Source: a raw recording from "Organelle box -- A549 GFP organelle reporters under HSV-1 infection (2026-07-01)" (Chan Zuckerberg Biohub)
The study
Live A549 human lung adenocarcinoma cells, each well carrying one GFP-tagged organelle marker, are filmed uninfected or infected with mCherry-tagged herpes simplex virus 1 at MOI 3, on a spinning-disk confocal every 3 hours.

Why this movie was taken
It is one of 9 uninfected control fields from well A1; 16 infected fields from well B1 share the marker. The collection allows organelle markers to be compared with and without virus. Nobody chose this field for what it shows. Four panels show one field: top left, GFP-NPM1, a nucleolus marker (maximum projection, which may not span the cells' whole depth); top right, label-free phase reconstructed from brightfield, one plane; bottom left, the mCherry channel for the virus, one plane; bottom right, Hoechst (DNA), one plane. Scale 0.351 µm per pixel. Seven frames, at 0, 3, 6, 9, 12, 15 and 18 h after virus was added to the infected wells; this well is the uninfected control. Fluorescence is shown at fixed contrast with gamma 0.7, and the brightest parts can saturate. Bleaching, drift and focus are not corrected. Cells can move, divide or detach unseen between frames. Fields of one well may overlap.

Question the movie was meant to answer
Without virus, do the NPM1 pattern, nuclei, cell shape and cell number change over 18 h, and how?

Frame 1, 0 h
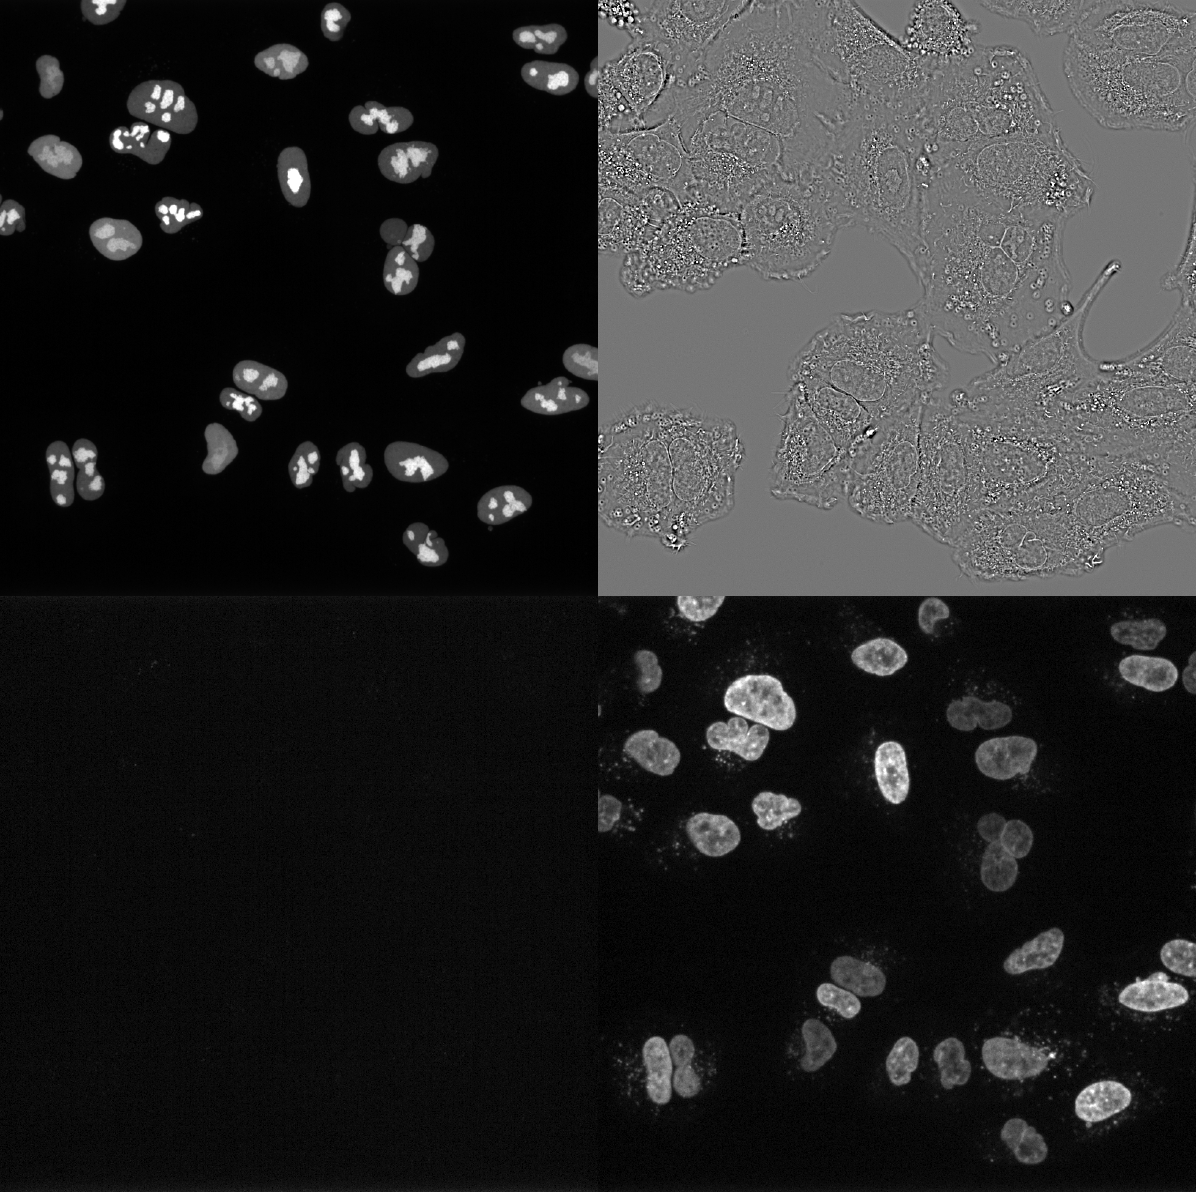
These A549 lung carcinoma cells are in interphase and appear to have assembled nucleoli, the sites where ribosomal RNA is transcribed and ribosomal subunits begin assembly. NPM1 concentrates in the outer granular component, where late pre-ribosome assembly takes place, and exchanges with a nucleoplasmic pool. That fits the bright, irregular, often lobed bodies set in a dimmer nucleus. In other work, nucleoli fuse, disperse at mitosis, and release NPM1 under nucleolar stress (PMC11312075) or during HSV-1 infection (PMC3019417), so this well sets the baseline for uninfected change.

Nucleolar number and the share of NPM1 held in nucleoli differ widely among the cells: some nuclei hold one compact nucleolus, others several. One kidney-shaped nucleus has mostly diffuse NPM1, and a few others lean the same way. Its nucleoplasmic NPM1 is about one and a half times that of strongly nucleolated neighbours, so weak nucleolar retention, perhaps from stress or lower rRNA output, explains it better than low expression. Many nuclei are lobed, and one cluster of three rounded nuclear bodies, one of them without a visible nucleolus, suggests a multinucleated or fragmented nucleus, probably from earlier faulty division. Hoechst shows no clear mitotic figure; the faint cytoplasmic specks could be dye in lysosomes or mitochondrial DNA.

The cells are spread and flat, joined in epithelial islands with open substrate to grow into, and one extends a long, thin process. The mCherry channel shows no viral signal, as expected without virus.

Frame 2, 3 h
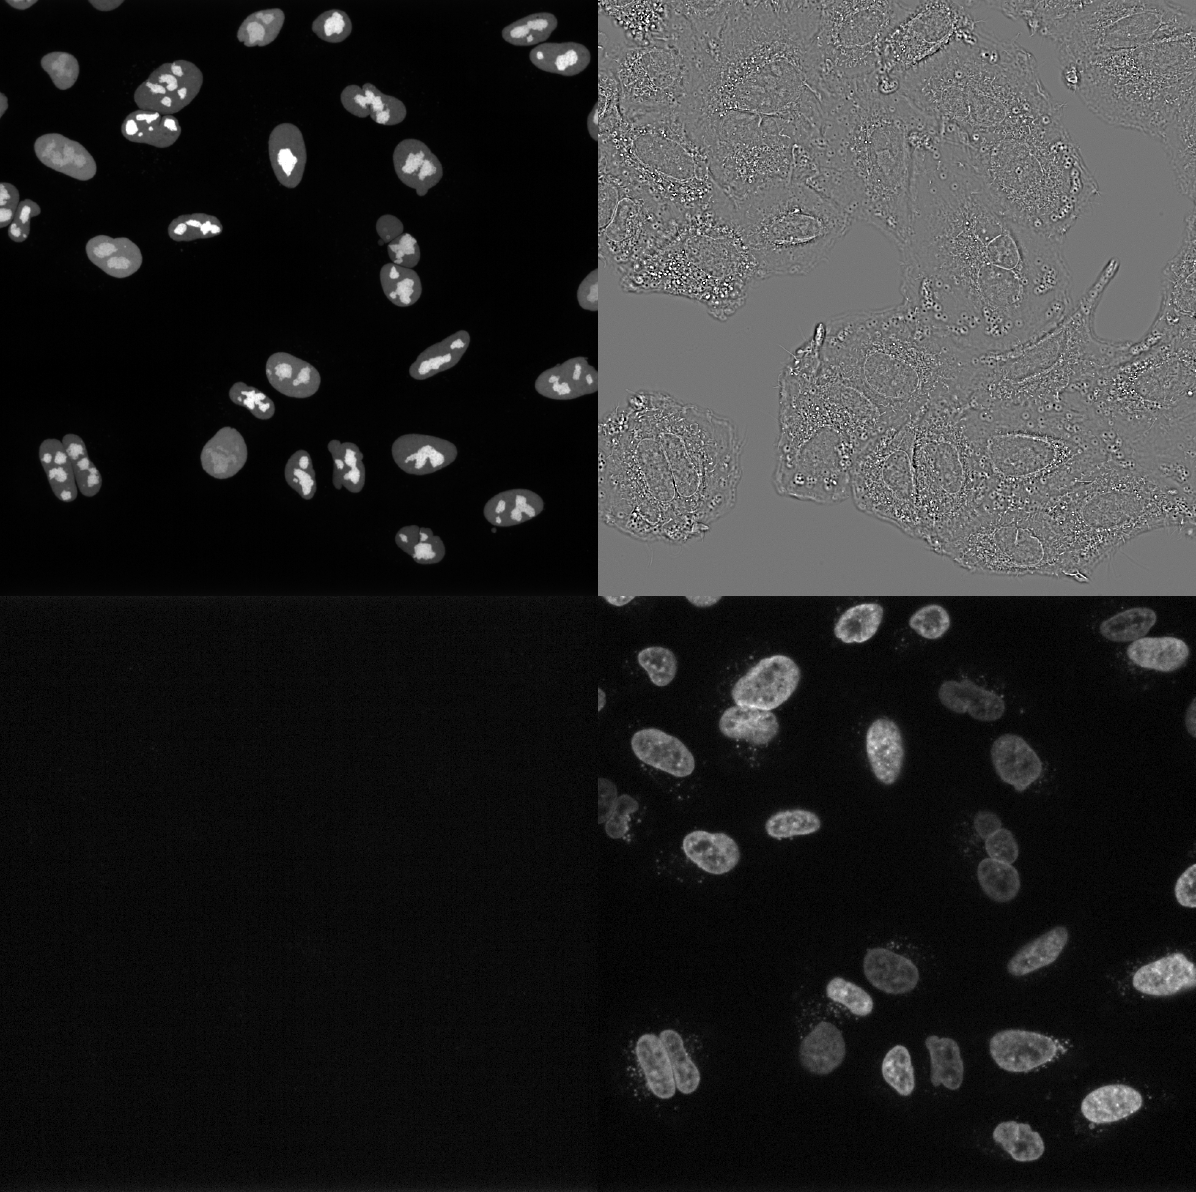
The cells remain in interphase, but several nuclei have relaxed into smoother, fuller shapes. The three-lobed nucleus beside its large neighbour is now nearly oval, the knobbly nucleus one cell away has become a smooth ellipse, and the indented nucleus of the compact upper cell has filled out as that cell elongated. In these cells the lobes were reversible deformations, whereas other nuclei keep their clefts and buds. Some nuclei also broadened: the formerly kidney-shaped one grew from about 150 to 210 µm² in projection, while the largest nucleus did not. Cell flattening, or easing of actomyosin or microtubule forces on the nuclear envelope, perhaps during recovery from handling, could explain the change. The NPM1 projection shows the same smoothing as the single Hoechst plane, so a shift of focus alone is unlikely.

Nucleoli persist while being rearranged within the changing nuclei, and the compact single nucleolus stays single, so NPM1 shows no general dispersal. The formerly kidney-shaped nucleus has rounded, yet its NPM1 remains mostly diffuse, so nuclear shape alone does not explain that pattern. The three-body cluster persists as a looser chain, supporting a lasting multinucleated or fragmented state.

Cells shift within the islands and remodel their edges, without a visible mitotic figure or clear death. The mCherry channel remains empty.

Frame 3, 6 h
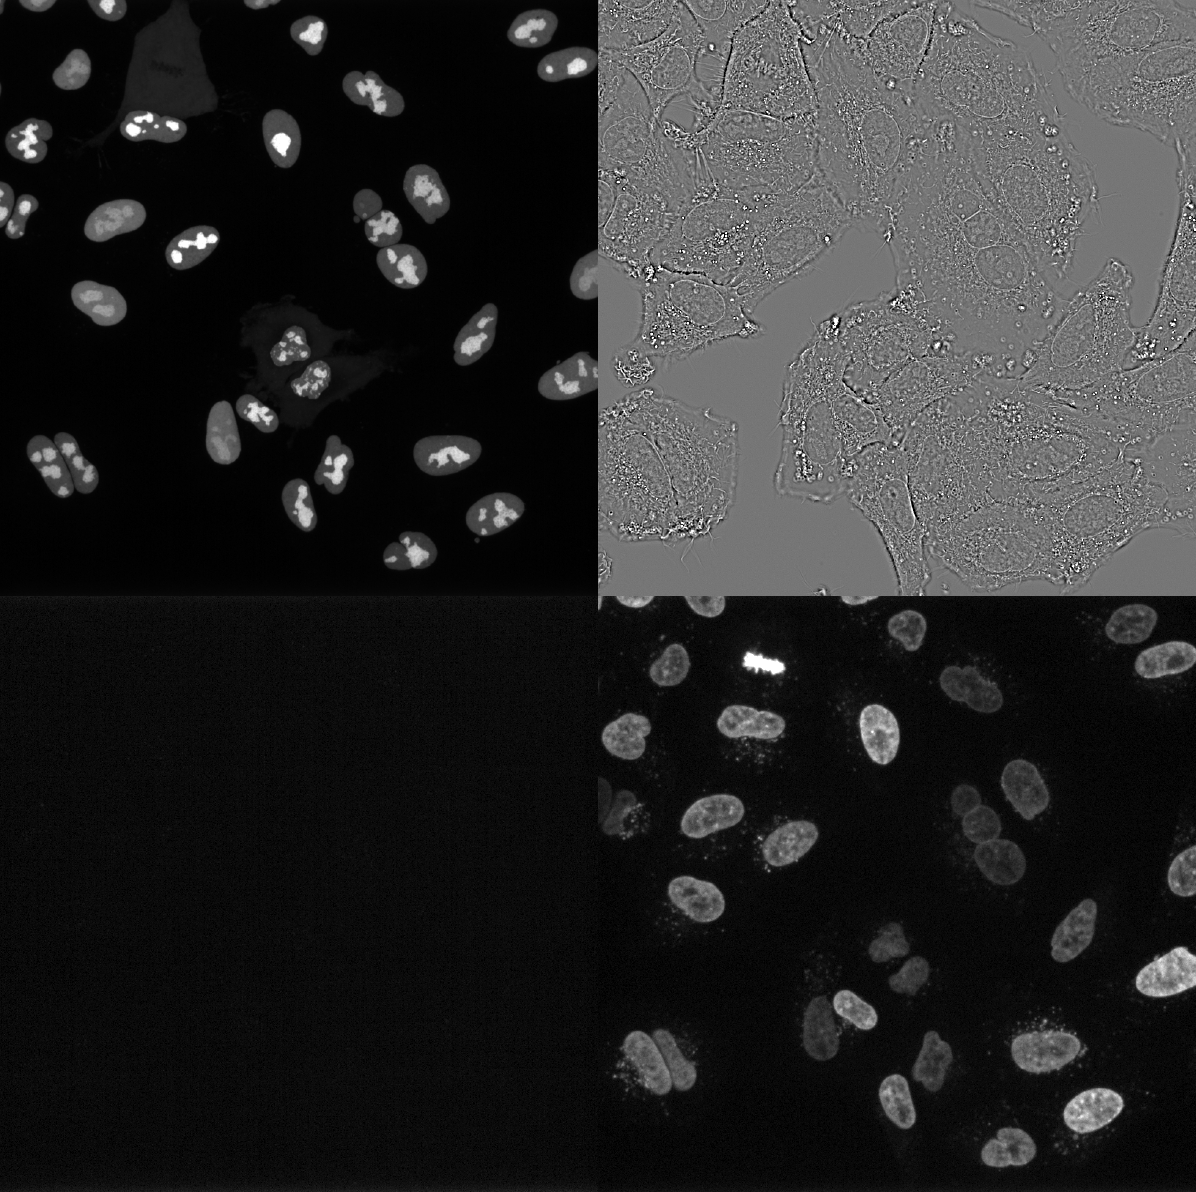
Cell division has begun to appear, and with it the reversible nucleolar disassembly that mitosis brings. The cell with the largest nucleus, next to the formerly three-lobed one, has reached metaphase: Hoechst shows a compact chromosome plate, its nucleoli are gone, and NPM1 fills the whole cell, outlining a still angular, spread body. In other work, CDK1 halts Pol I transcription; NPM1 is itself a CDK1 substrate, and phosphorylation weakens its RNA binding and helps it detach from the nucleolus (PMC11312075). With the envelope open, NPM1 spreads into the cytoplasm.

A second cell, in interphase at 3 h, has probably divided unseen. Two small, irregular sister nuclei now lie where its single nucleus was, each with several fragmented nucleolar bodies, while the surrounding cytoplasm retains dim NPM1. This fits late telophase or early G1, when NPM1 is reimported and nucleoli rebuild.

Interphase neighbours keep their nucleoli, and the diffuse-NPM1 nucleus, now elongated, stays mostly diffuse without mitotic chromatin. The cell with the long process has broadened. mCherry remains empty, so NPM1 dispersal here needs no virus.

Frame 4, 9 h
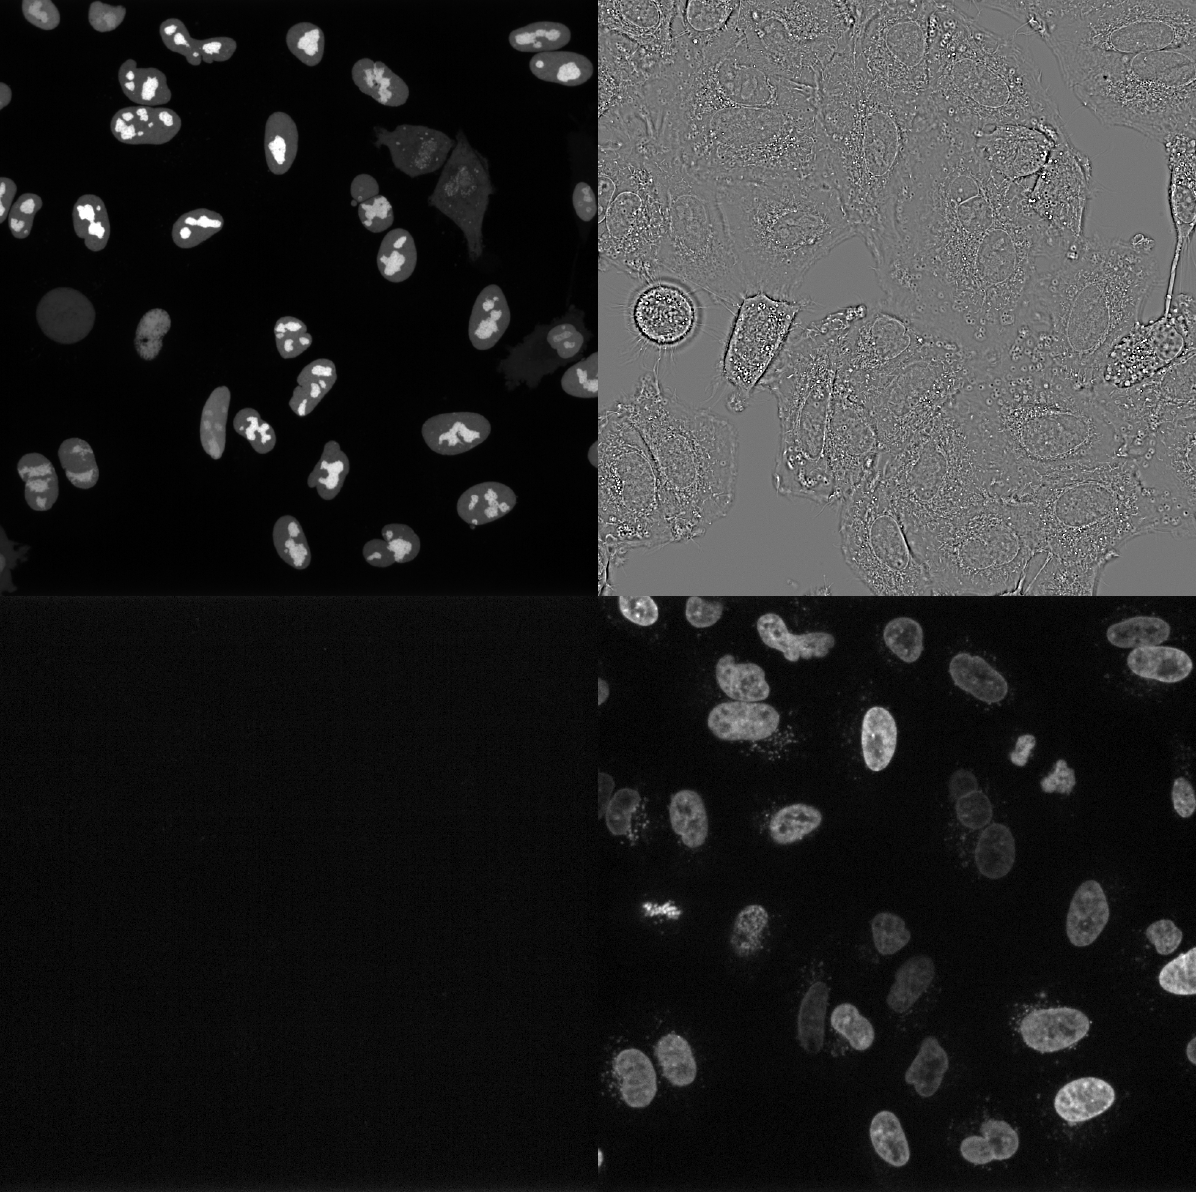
Cell division now dominates, with cells at successive stages showing NPM1 leaving and rebuilding nucleoli. At the open gap, one cell has rounded up, with a chromosome plate in Hoechst and NPM1 throughout its body. Its retracted neighbour is probably in prophase: chromatin is clumped and nucleoli have dissolved, yet NPM1 stays nuclear, suggesting the envelope still holds. These probably derive from the two dim-nucleolus cells there at 6 h.

Near the three-body cluster, an interphase cell has become two daughters in telophase, with small dense nuclei, mostly cytoplasmic NPM1, scattered foci and faint chromatin-associated signal. Another apparent daughter pair near the field edge, further along, is joined by a thin strand, probably a cytokinetic bridge.

The sisters from 6 h have cleared cytoplasmic NPM1 and merged their fragments into fewer, larger nucleoli, supporting early G1 reassembly. The metaphase cell has probably produced the two lobed, nucleolated nuclei nearby. The diffuse-NPM1 nucleus remains diffuse, and mCherry is empty.

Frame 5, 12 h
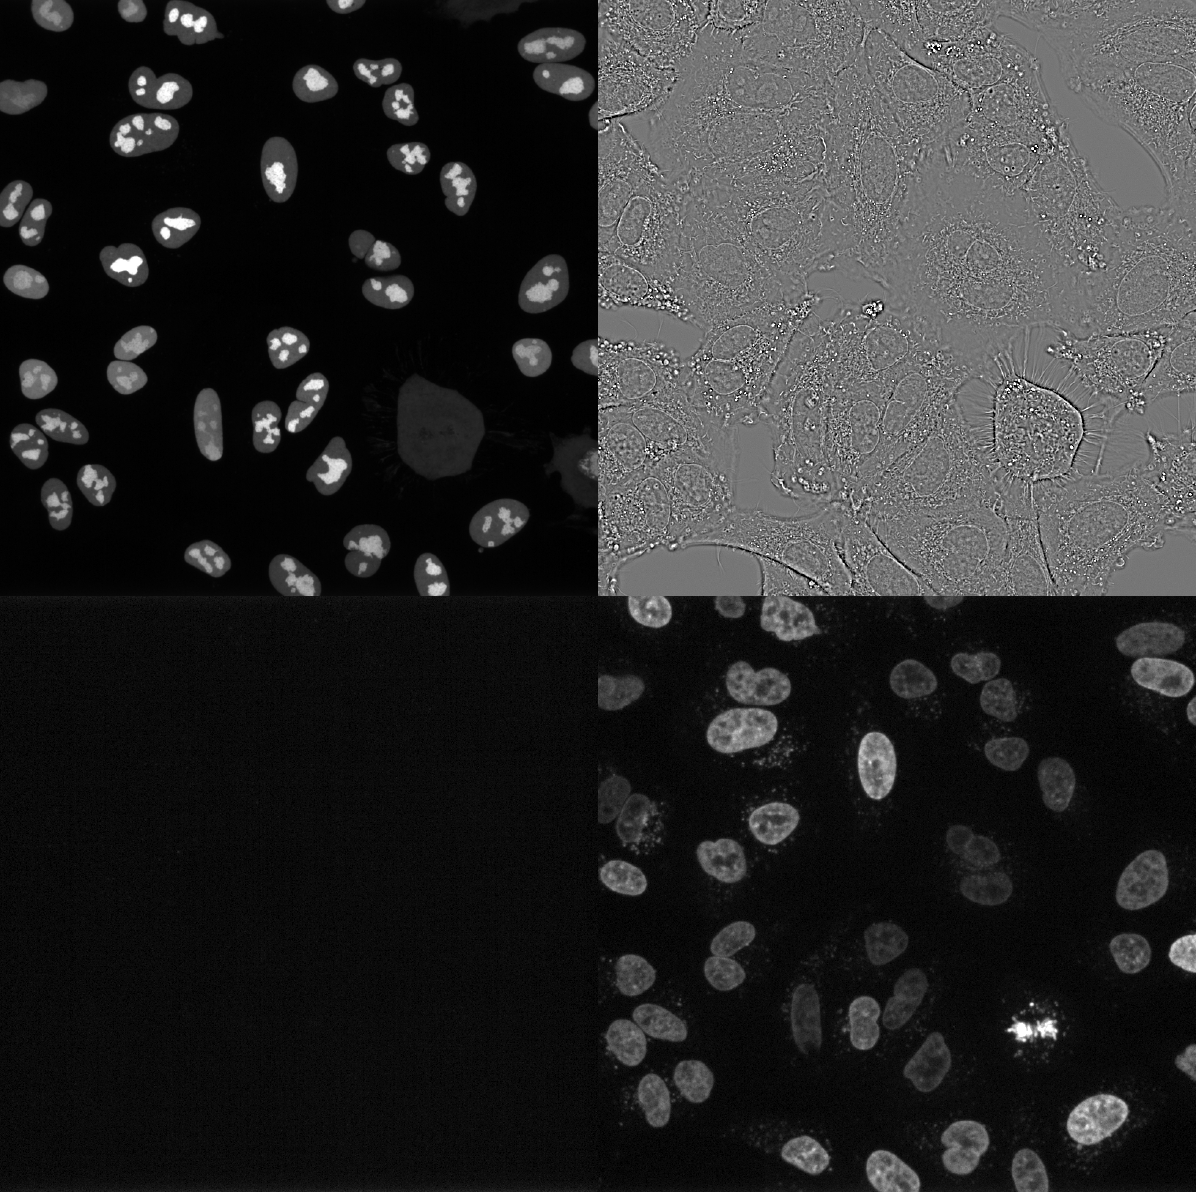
Most of the cells caught dividing at 9 h have re-entered interphase, so mitosis and nucleolar rebuilding fit within one three-hour interval. The telophase daughters above the three-body cluster now have smooth nuclei, clear cytoplasm and branched nucleoli, showing that NPM1 was reimported and recruited to new nucleoli. The rounded cell and the presumed prophase cell at the gap have probably produced the dim-nucleolus nuclei there, and the cells have spread again. Their raised nucleoplasmic NPM1 could mean incomplete reassembly, or a pattern inherited from their similarly dim parents.

Two nuclei below the gap have apparently become four, and one near the top has become two, suggesting unseen divisions; migration may add to the higher count.

The large interphase cell toward the lower right has entered mitosis: NPM1 fills its body and is weaker at the condensed chromosomes, which lie in an uneven, two-clump plate, while retraction fibres keep it anchored. An edge cell is further along: bright NPM1 patches already sit on its compact chromatin while the cytoplasm still holds some NPM1, which fits late telophase or early G1. The diffuse-NPM1 nucleus and the three-body cluster persist, and mCherry stays empty.

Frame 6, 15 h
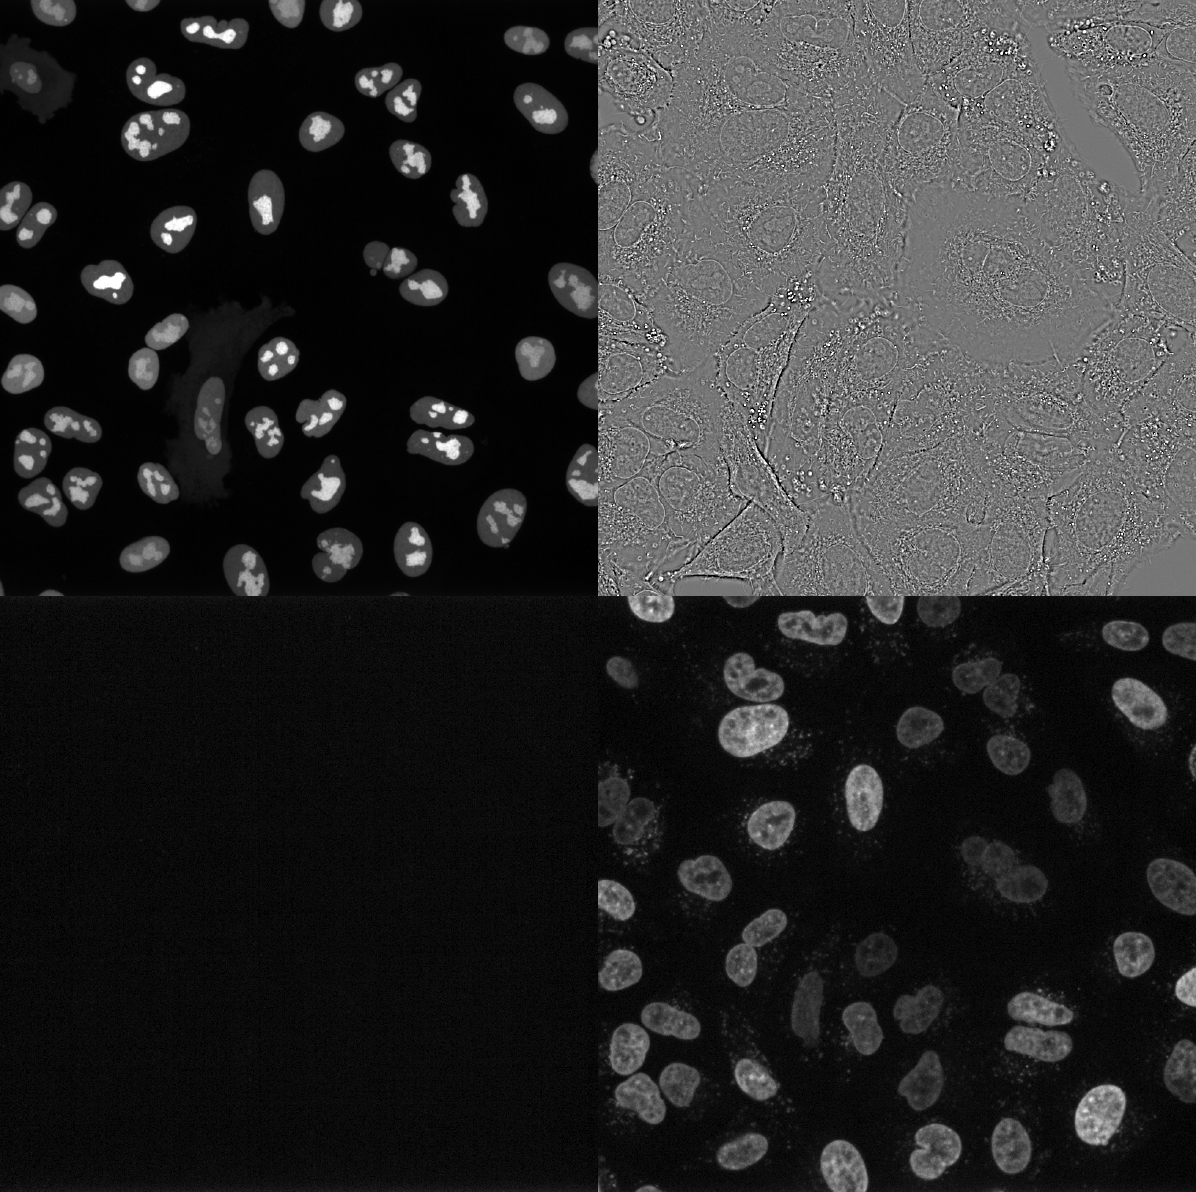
The metaphase cell has completed division: two elongated, parallel daughter nuclei with bright, separate nucleoli now lie in its place and the body has spread again, so mitotic exit and nucleolar rebuilding again fit within three hours. A large nucleolated nucleus now lies where the edge cell was rebuilding its nucleoli, though the field border leaves its identity uncertain.

The long-standing diffuse-NPM1 cell has changed differently. NPM1 now fills its flat, elongated cytoplasm, and its nucleus has lost about a third of its NPM1 since 12 h, yet the nucleoplasm remains roughly six times brighter than the cytoplasm and small nucleolar bodies stand out more. Hoechst shows one uncondensed nucleus of unchanged size. With no sign of mitosis, nuclear envelope rupture is a plausible guess, especially given the knob at one nuclear end. Stress-driven export is an alternative; mitotic slippage fits the unchanged nucleus less well. A second cell near the edge has cytoplasmic NPM1 around a nucleus smaller than the one there at 12 h, perhaps early G1 with its sister out of view.

The dim-nucleolus pair is unchanged after three hours, favouring an inherited pattern over slow reassembly. Spreading cells have closed most gaps, leaving only a few per cent of the field bare, and the three-body cluster persists. mCherry stays empty.

